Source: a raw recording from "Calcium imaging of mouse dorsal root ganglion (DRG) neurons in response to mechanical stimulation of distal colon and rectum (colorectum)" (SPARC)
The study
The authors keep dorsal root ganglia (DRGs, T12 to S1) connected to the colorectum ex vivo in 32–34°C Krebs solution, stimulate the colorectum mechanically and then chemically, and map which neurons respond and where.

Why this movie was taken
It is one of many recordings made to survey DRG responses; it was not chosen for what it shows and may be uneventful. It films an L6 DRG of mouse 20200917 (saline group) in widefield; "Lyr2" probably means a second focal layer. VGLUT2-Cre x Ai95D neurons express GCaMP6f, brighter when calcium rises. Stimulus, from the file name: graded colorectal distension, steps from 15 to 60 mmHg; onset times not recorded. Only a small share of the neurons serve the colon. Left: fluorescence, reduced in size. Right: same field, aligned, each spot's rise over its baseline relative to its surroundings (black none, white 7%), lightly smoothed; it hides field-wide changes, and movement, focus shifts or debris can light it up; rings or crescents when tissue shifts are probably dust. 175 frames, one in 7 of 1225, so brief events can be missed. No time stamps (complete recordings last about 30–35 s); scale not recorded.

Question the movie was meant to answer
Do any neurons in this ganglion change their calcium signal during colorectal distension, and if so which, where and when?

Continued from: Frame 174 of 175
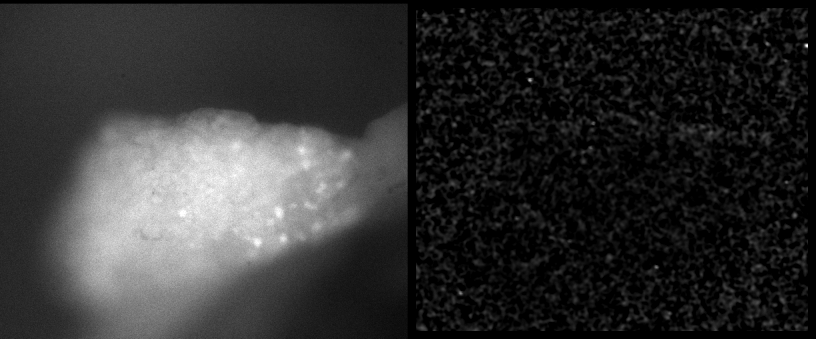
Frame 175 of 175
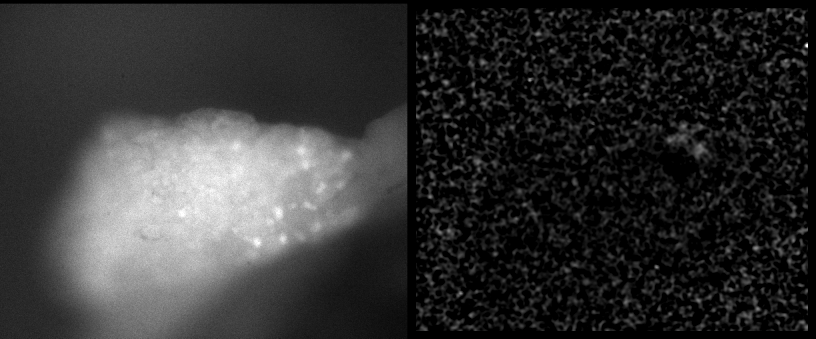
The ganglion stays still as the recording ends, and no neuron shows a convincing calcium response. The patch inside the upper margin near the taper returns as two or three irregular clumps, with its dark partner on the inner side, four frames after its previous peak and so on time in its regular cycle. One clump is near soma size and the onset is fast enough for spikes, but no cell body brightens beneath it, and noise across the whole field also rises in this last frame, which exaggerates the clumps.

Across the movie, then, one neuron mid-ganglion is a probable distension responder. It brightened briefly as the third and fourth pulls on the ganglion began, and again after the last release, while staying fixed in the tissue. The bright somata near the taper did not respond independently of movement. Other colonic afferents could still lie outside this focal layer or have fired too little to detect.

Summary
The L6 ganglion houses sensory somata whose peripheral axons supply many targets, only a few of them the colorectum. Gut stretch depolarises mechanosensitive endings; if the resulting spikes invade the soma, calcium enters and GCaMP6f brightens quickly, then fades as calcium is cleared.

The ganglion was pulled sideways four times and held, at frames 8–31, 40–64, 73–97 and 106–129, partly relaxing between holds and creeping back after the last until about frame 147. Each hold lasted 24–25 frames, about 5 s if the recording lasts 35 s, and the same frames recur in two other recordings of this ganglion. The same type of preparation was distended elsewhere in steps of 15, 30, 45 and 60 mmHg, 5 s each [PMC6513768], so these holds are very probably the pressure steps. The pull was about 0.9, 1.3, 1 and 2.2 soma widths.

One small spot mid-ganglion behaved like a neuron. It rose from frame 73 to about 4% at 77 and was back to baseline by 87, rose to nearly 3% at 108, and rose again to 3–4% at 143–156. The bright somata stayed essentially steady, apart from changes of a few percent that tracked the displacement. A patch inside the upper margin alternated with a dark partner about every four frames (roughly 0.8 s) whether or not the ganglion moved; it was probably a loose, out-of-focus structure swaying, not activity.

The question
Probably yes, for one neuron. It lies mid-ganglion, between the isolated bright cell and the taper group, and brightened at the onset of the third and fourth steps, with no clear response to the first and only a trace (about 1%) at the second. Movement explains it poorly: it stayed at the same place in the tissue while the ganglion shifted, faded during steady holds, and did not follow displacement. A faint rise at the same place near the second and fourth steps in another layer gives weak further support; the third step there gave none. If the pressures rose in order, this pattern suggests a higher-threshold afferent, but the class is a guess. The late event, about 2.6 s after the last release, shows that it can also fire without a step. No other responder was found, but brief rises below about 4–5% would be missed in this noise, as would out-of-focus cells.

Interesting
1. The neuron answered step onsets and then fell silent while stretch continued, yet fired again after release. Rapid adaptation, colonic contraction after unloading, or spontaneous firing could explain this. Confidence that it is a neuron is fairly good, but that it encodes distension only moderate. All 1225 frames, repeated steps with recorded pressure, and trials with relaxed gut muscle or a cut pelvic nerve would test it.

2. Distension pulled the ganglion by up to two soma widths, probably through its nerve. The third pull was smaller than the second, so displacement is not a simple readout of pressure. Such tension might also load axons directly. Recording with the nerve slackened, alongside pressure and displacement traces, would separate gut stretch from nerve stretch.

3. A minority of somata, clustered near the taper, stayed bright throughout. This could reflect more sensor, raised resting calcium, injury during dissection or sharper focus. The steadiness is fairly certain, the cause unknown. Z-stacks, a high-potassium challenge, injury-marker staining (ATF3, allowing time for its induction) and colonic retrograde tracing would help.

